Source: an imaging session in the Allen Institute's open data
# A motionless grating and a restless visual cortex

A striped pattern that sits unchanged on a screen for seven seconds might be expected to excite the visual cortex briefly and then fade. In this mouse, at the first stage of training on a visual task, it did not fade. One set of neurons answered its arrival and fell quiet, while another, equally large, took seconds to build up. Two horizontal gratings, presumably differing only in where the bars lay, engaged almost separate populations. Under vertical bars, hundreds of active cells would abruptly give way to hundreds of others with no change on the screen, most likely because the eye had moved. And when the mouse stood still, the deepest cells repeatedly broke into a rhythm of four beats per second.

## The circuit and the experiment

Primary visual cortex receives the eye's signals through the thalamus, mainly in layer 4, and passes them to layers 2/3 above and layer 5 below. Many of its neurons prefer edges of one orientation. The classical "simple" cells also need light and dark to fall on particular parts of their small window on the world, whereas "complex" cells tolerate a shift.

The mouse was a five-month-old female whose neurons, excitatory and inhibitory alike, made the calcium indicator jGCaMP8s in a form concentrated in the cell body. Most of the cells will have been excitatory. A two-photon microscope followed 3,412 of them, about 11 times a second, in eight planes 400 µm wide and nominally 50 to 320 µm deep. Activity is given here as the percentage rise of a cell's fluorescence above its baseline.

The mouse was head-fixed on a running disc. After five minutes of grey screen, a stationary grating stayed on for 15 minutes, switching between vertical and horizontal 121 times, every 6 to 11 seconds. A drop of water followed each switch by 0.14 seconds, whatever the mouse did. Each orientation came in two versions, one turned 180° from the other. Such a turn keeps the orientation but can put dark bars where light ones were. I assume it did so here, and that 0° meant vertical, as is conventional. Five more minutes of grey and ten showings of a 30-second film ended the session.

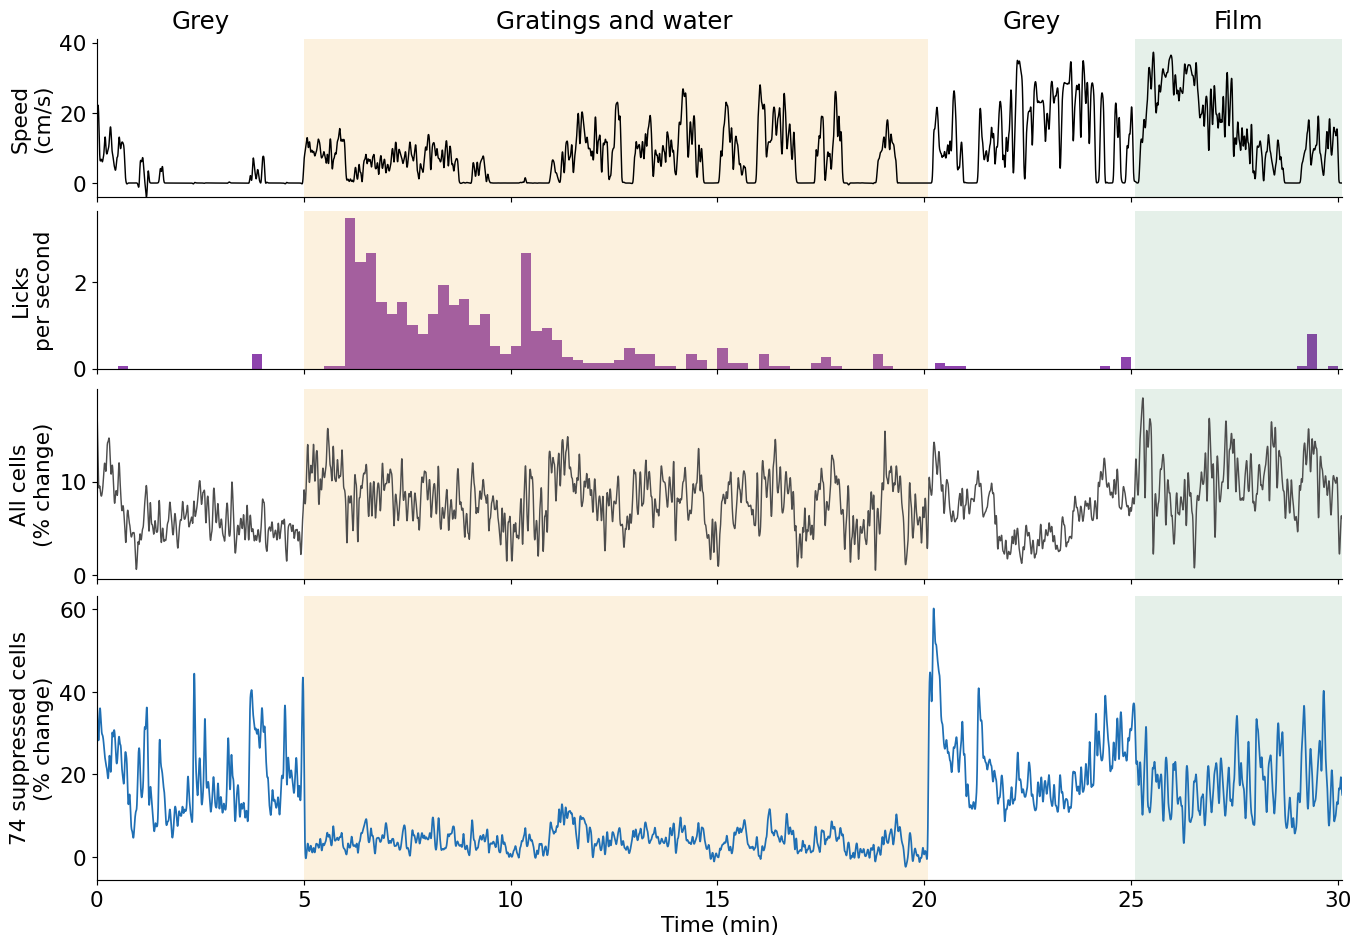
The mouse all but ignored the first eight drops. She then licked within a second of 38 of the next 42, and lost interest, licking after only 5 of the last 46. Even then she halved her running speed after a typical switch, so she still noticed the grating or the delivery of water. Nothing here shows that she had learned to link the two.

The standard results held. In all, 38% of cells responded at the onset of a grating, 67% distinguished among the gratings four to six seconds later, and 76% did one or the other. The population told vertical from horizontal on all 120 full-length presentations. During the gratings, movement went with higher activity in 38% of cells and lower activity in 9%; on grey the two were about equally common. All the measurements that follow come from this one session.

## Two horizontal gratings engage different cells

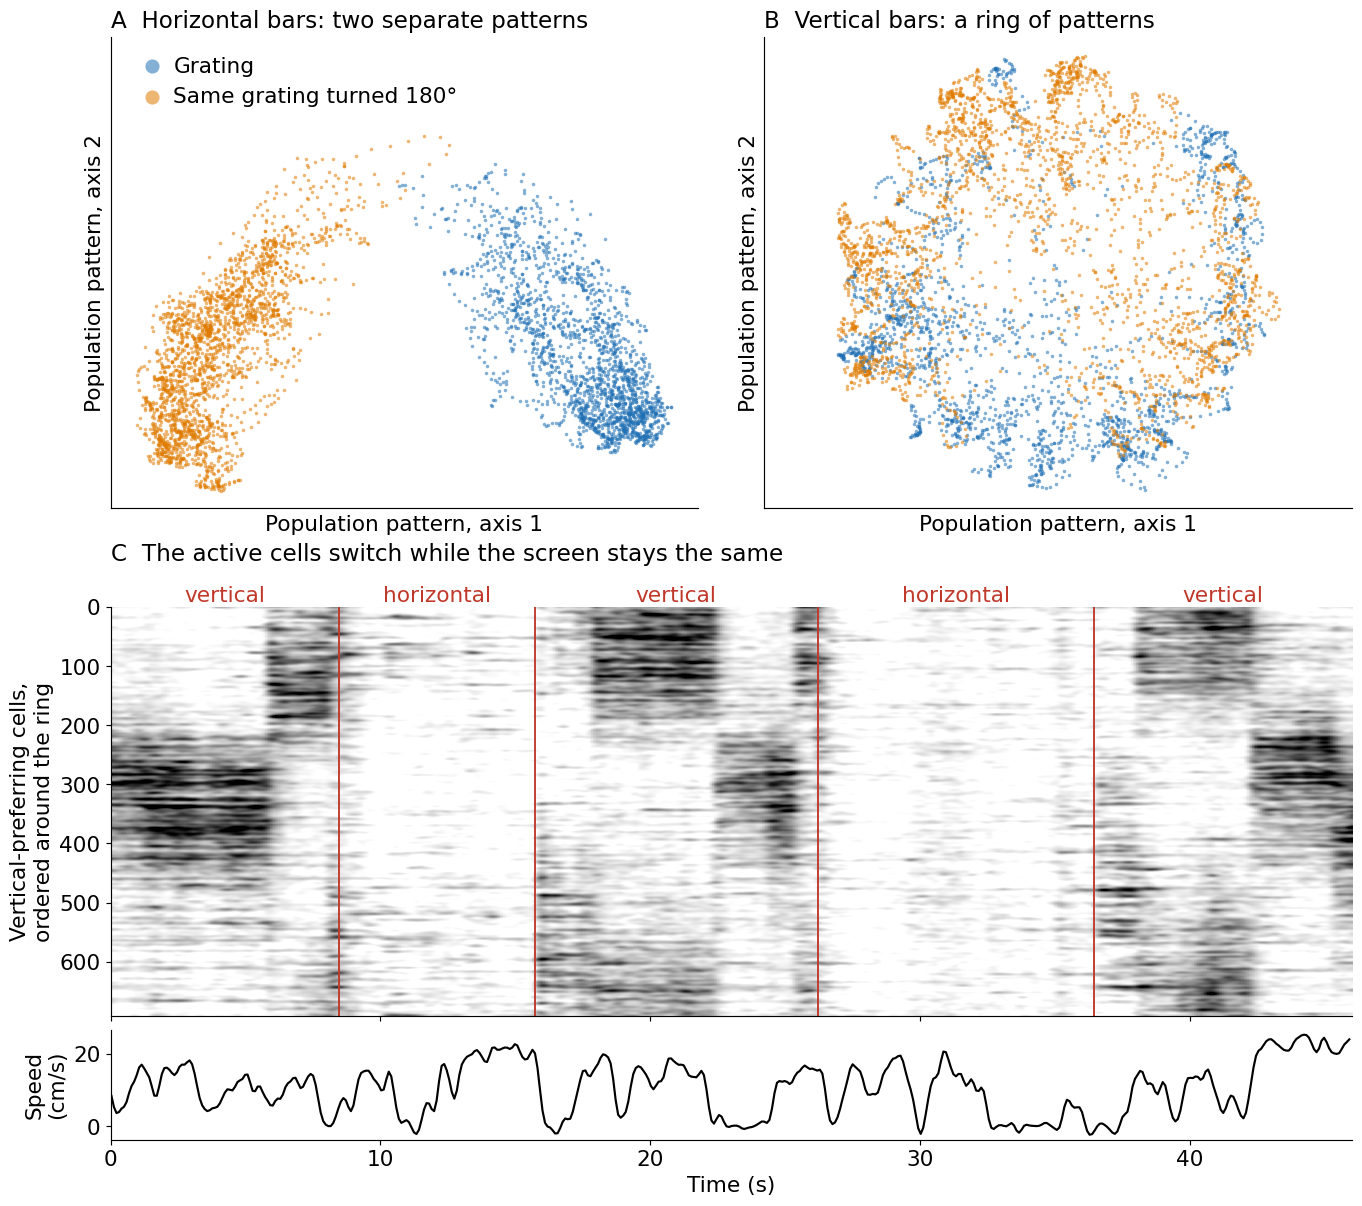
To most cells that preferred horizontal bars, the wrong horizontal grating was scarcely better than a vertical one. About 1,000 such cells averaged 32% late in their preferred grating, 5% in its turned twin and 4% under vertical bars, on trials other than those used to pick them. The population's pattern of activity correlated at 0.40 between repeats of one horizontal grating and near zero between the twins. It identified the twin correctly on 60 of 60 presentations. In panel A, where each dot is the population's state at one moment, the twins occupy opposite sides.

This is how simple cells behave: a bar that excites them in one position fails when light and dark trade places. The sustained activity in this patch of cortex therefore seems to describe the local layout of light and dark, and only a small part of it signals "horizontal" regardless of position.

## Under vertical bars, activity jumps around a ring

The vertical twins gave what looked like the opposite result. Only 1.3% of all cells reliably distinguished them, against 34% for the horizontal pair. The population identified the vertical twin on just 41 of 60 presentations, slightly better than chance.

Yet the roughly 900 vertical-preferring cells were highly selective for something. Their joint activity lay around a ring (panel B), with each cell most active in its own sector. Cells in the upper four planes and cells in the lower four, taken separately, agreed on the current position on this ring to within a median of 8° out of 360°. Unrelated moments differed by about 90°.

The population would hold one position for seconds and then jump (panel C). There were 63 jumps of more than 60° within half a second, all while the screen was unchanged. They came about 13 times a minute when the mouse was moving and, on a generous count, twice a minute when she was still. Newly recruited cells rose to about 45%, as much as the 46% that a real switch of grating produced during running. Horizontal bars gave no comparable exchange between the twins' populations: activity stayed on the correct side 99.7% of the time.

Eye movements are the likely cause. In other Allen Institute recordings, about 97% of the rapid eye movements of head-fixed mice were closer to horizontal than vertical, and they averaged nearly 7° (King and colleagues, 2023). A sideways glance slides horizontal bars along their own length and changes little on the retina. It carries vertical bars across each cell's window and so selects new cells. Because a grating repeats, the possible patterns close into a ring.

This account predicts that, with the eye at rest, the two vertical twins should lie on opposite sides of the ring. Roughly, they did. On the 18 vertical presentations when the mouse stood still, their average positions were 177° apart, although single presentations typically strayed by about 45°. During rest, a vertical grating that returned after a horizontal one resumed a median of 17° from where it had left off, whereas its twin started 142° away (6 and 9 cases).

Running speed hardly predicted position on the ring. Movement of the brain would not explain why the exchange was specific to one orientation, or why it depended on the twin shown. Still, no measurement of eye position was available, so the glances are an inference. If it is right, much of the apparent unreliability of these cells is an accurate report of a shifting retinal image.

## Fast cells hand over to slow ones

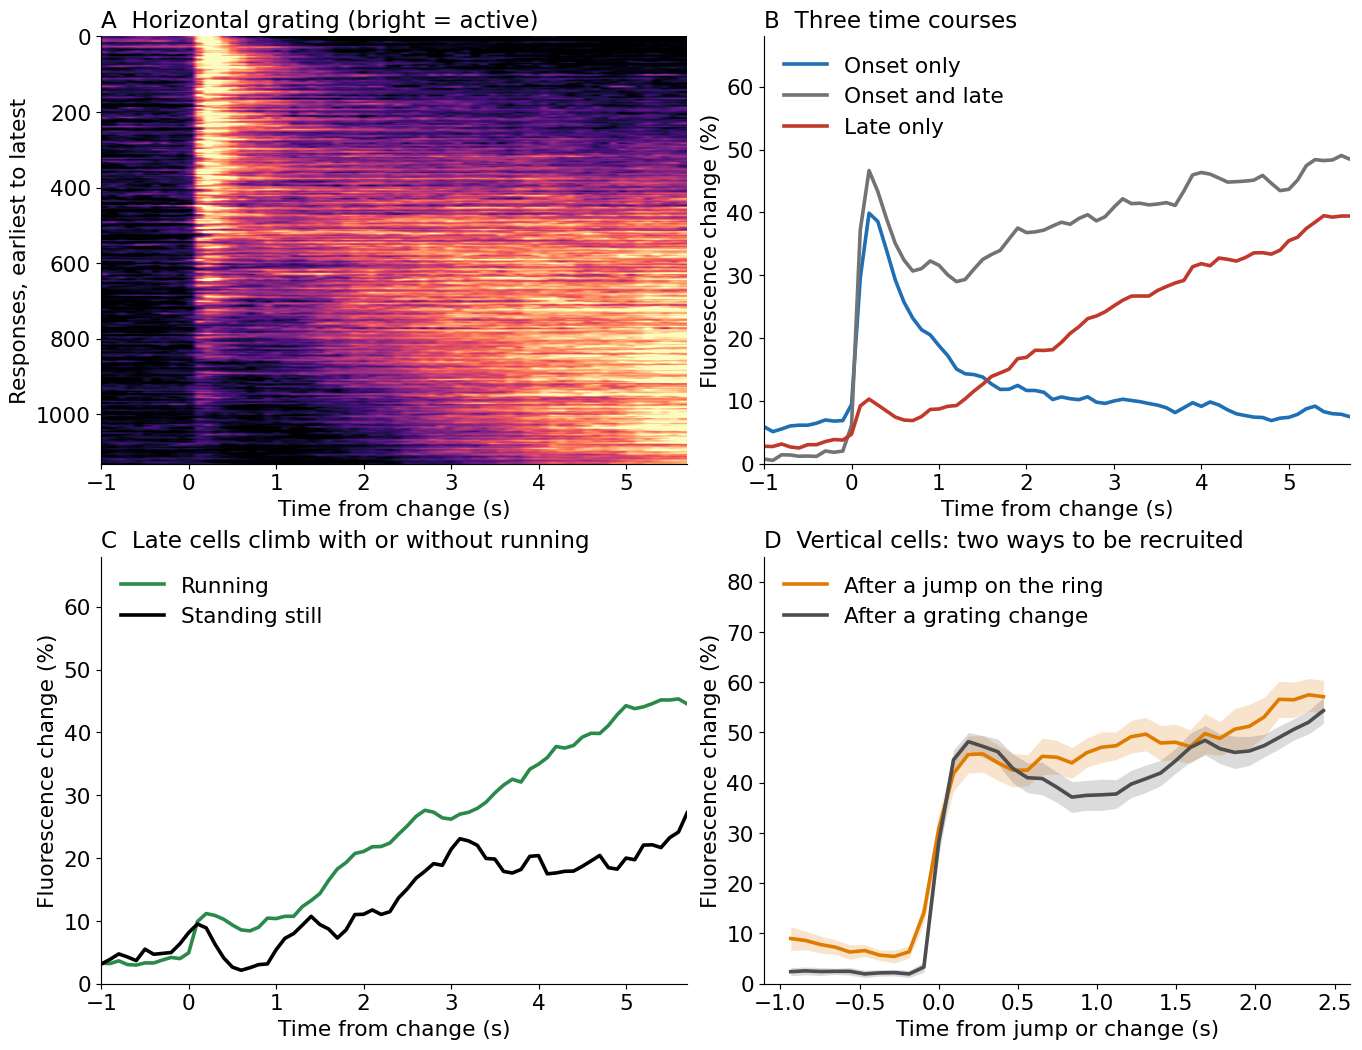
Horizontal bars, being little disturbed in this way, reveal what the circuit does with a steady image. Of 1,131 strong responses in 971 cells, 38% were confined to the onset, 40% appeared only late and 21% had both parts, though these classes shade into one another (panels A and B). On separate trials, the onset-only cells reached 34% in the first half second and had sunk to 8% after five seconds, close to where they began. The late cells did the reverse. They stood at 10% just after one second and at 38% after five, passing the halfway point at about 2.5 seconds. They climbed on 28 of 29 presentations, and on the longest presentations they levelled off at around six seconds.

The same picture was thus carried by largely different cells at different times. The pattern that distinguished the horizontal twins at onset correlated at only about 0.35 with the pattern that did so late, although each was highly repeatable (0.82 and 0.93). That overlap was still enough for the onset pattern to identify the twin seconds later.

Accumulating calcium probably exaggerates the climb, since the firing inferred from it only about doubled. But a sluggish indicator is unlikely to be the whole explanation. The late cells lost half their signal about 0.3 seconds after their grating left, and the tissue surrounding them showed almost no climb. The climb occurred with and without licking. It survived standing still, though it reached 23% then, against 45% during running (panel C). Expectation of the next drop also fits poorly. Every grating led to water, but each cell climbed mainly for its own, and the late cells rose from 10% to 34% during the very first grating, before any water had come. Vertical-preferring cells also kept rising after a jump on the ring, which brought no reward (panel D).

Other work offers a mechanism. During ten seconds of a drifting grating, about as many layer 2/3 cells gain responsiveness as lose it, depending on the balance of their input from two classes of inhibitory neuron, parvalbumin and somatostatin cells (Heintz and colleagues, 2022). This session shows a similar division for a stationary image, at all depths sampled. My guess is that inhibition recruited at onset gradually loosens and releases cells whose visual drive has persisted. Slow changes in the retina or thalamus could also contribute.

A lull followed the onset. Mean activity across all cells went from 8.6% before a switch to 13.7% just after it, fell to 5.4% at a little over one second, and then recovered. Behaviour shaped this lull. It reached 4.0% when the mouse licked, which was also when she slowed most. It almost vanished on the 17 trials when she kept up her speed and did not lick, although the late cells still climbed. It was also present when she was still throughout, so slowing down cannot be its only source. With running taken into account, licking went with lower activity in at most a few per cent of cells, and no distinct group of lick-excited cells stood out.

## At rest, gratings bring out a 4 Hz rhythm

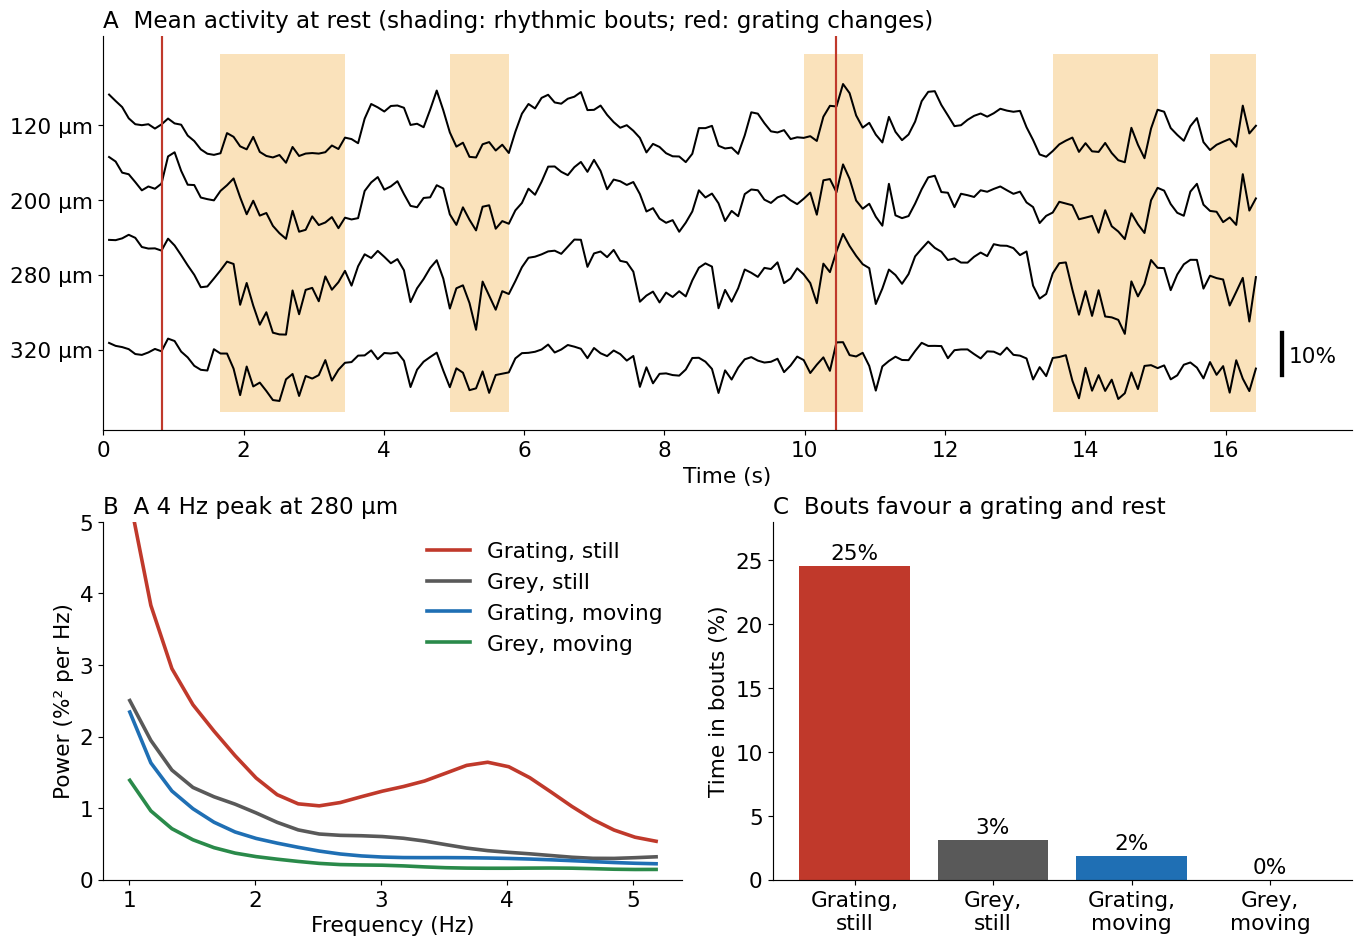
In 77 bouts, typically a second long, the cells rose and fell together at about 3.9 Hz. The rhythm depended on both the screen and the animal's state. It filled 25% of the time when the mouse was still in front of a grating, 3% when she was still in front of grey, and 2% when she was moving in front of a grating. It was rare in both grey periods, before and after the task, so it did not simply grow with fatigue. Nor was it confined to the moments after a switch.

The deep cells expressed it most. Power at 3 to 5 Hz was 4.4 times higher at rest than during movement at 280 µm, and 3.4 times higher at 320 µm, compared with about twofold between 80 and 200 µm. Averaged over beats, at least 97% of deep cells moved in step, though only about two-thirds visibly did so on any one beat. Movement of the tissue should brighten some cells and dim others, and it should not depend on the picture. Licking was not the source either, since the bouts were just as common at rest when no lick was near.

Although synchronous, the bouts were periods of low activity. The population mean fell from 6.2% to 2.6%, and 82% of cells were less active than in the surrounding rest. The signal separating the two horizontal gratings shrank by about half, though it still pointed to the right one 91% of the time.

Electrical recordings have described a visually evoked 3 to 5 Hz oscillation that reduces the responsiveness of mouse visual cortex (Einstein and colleagues, 2017). It has been tied to the loop between thalamus and cortex and likened to the alpha rhythm (Nestvogel and McCormick, 2022). This is probably the same phenomenon. Steady visual drive may tip that loop into alternating bursts and silences once the mouse stops moving. Pausing to drink may be enough: bouts followed 6 of 29 switches on which the running mouse licked, and none of 31 on which she did not.

## The earliest and latest responses lie 40 µm apart

Cells at 200 µm responded first, reaching half their peak about 50 ms after a switch. The response followed at 60 ms at 160 µm and at 75 to 80 ms nearer the surface. The two deepest planes responded at 70 to 75 ms. Such timing can be resolved because the switches fell at varying moments between the microscope's frames.

Cell bodies were small and tightly packed from 120 to 240 µm, 10.6 to 11 µm across, against nearly 13 µm in the two deepest planes. The timing suggests thalamic input arriving in layer 4 near 200 µm, and the larger cells beneath suggest layer 5. That would put these layers shallower than their usual depths, so either the nominal depths or my assignment may be off. Sustained selectivity for the gratings was commonest at the bottom, in 84% of cells at 320 µm against about 60% in the upper four planes.

The surprise was at 240 µm. Directly below the fastest cells, the population took about 140 ms to reach half its peak (plausible range 105 to 160 ms). The figure depends on how light from the surrounding tissue is treated, but even with that light left in, this plane was the slowest, at 95 ms. It may sample a thin tier near the border of layers 4 and 5 that is first inhibited, or is driven indirectly. That is a guess from a single plane.

## Some cells are suppressed for the whole task

A small group of 74 cells, about 2%, was suppressed by both orientations, whether the mouse was moving or still (bottom trace of the first figure). They averaged 18% during the opening grey screen, dropped as the first grating appeared, and stayed near 4% for 15 minutes. When grey returned they rebounded to 42% over the first five seconds, then averaged 22%. The abrupt edges and the recovery argue against bleaching or drift.

These cells resemble the neurons that other studies call suppressed by contrast, some of which are inhibitory cells containing the peptide VIP. Their identity here is unknown. One result counts against a general dislike of contrast: during the film they kept most of their activity, averaging 18%, and 73 of the 74 followed its content. They may be ordinary selective cells that receive the inhibition a large grating recruits but little of its excitation.

A milder suppression was widespread. Among 627 cells with sustained responses to horizontal bars, 77% were less active under vertical bars than on grey while the mouse moved, averaging 2.5% against 6.8%. Inhibition shared between cells of different preferences would produce this, as would the withdrawal of excitation.

## Preferences hold, and almost no cell is unresponsive

Of 1,156 cells that were clearly selective in the first half of the task, 93% preferred the same orientation in the second half, although the mouse had largely stopped drinking by then. Among horizontal cells, 89% kept the same favourite twin. Only 61% of vertical cells did, which could be mistaken for rapid drift in their tuning. But their preferred positions on the ring moved by a median of just 13°. The cells were stable, and what varied was probably the image reaching them.

About a quarter of the cells showed neither an onset response nor a sustained preference for any grating. Yet 73% of these tracked position on the ring under vertical bars, mostly weakly, and 97% followed the film. Overall, 98% of cells repeated some part of their activity from one showing to the next, beyond what running, the surrounding tissue and the population average could explain. The same criterion passed under 1% of cells during grey screen. Many of the film responses were modest, with a typical correlation of 0.26 between showings.

Under 1% of cells responded to neither gratings nor film, or 3% with a stricter standard for the film. Completely silent neurons may have escaped detection altogether. Among the neurons that could be seen, apparent indifference to gratings may often have meant that the right edge seldom fell in the right place.

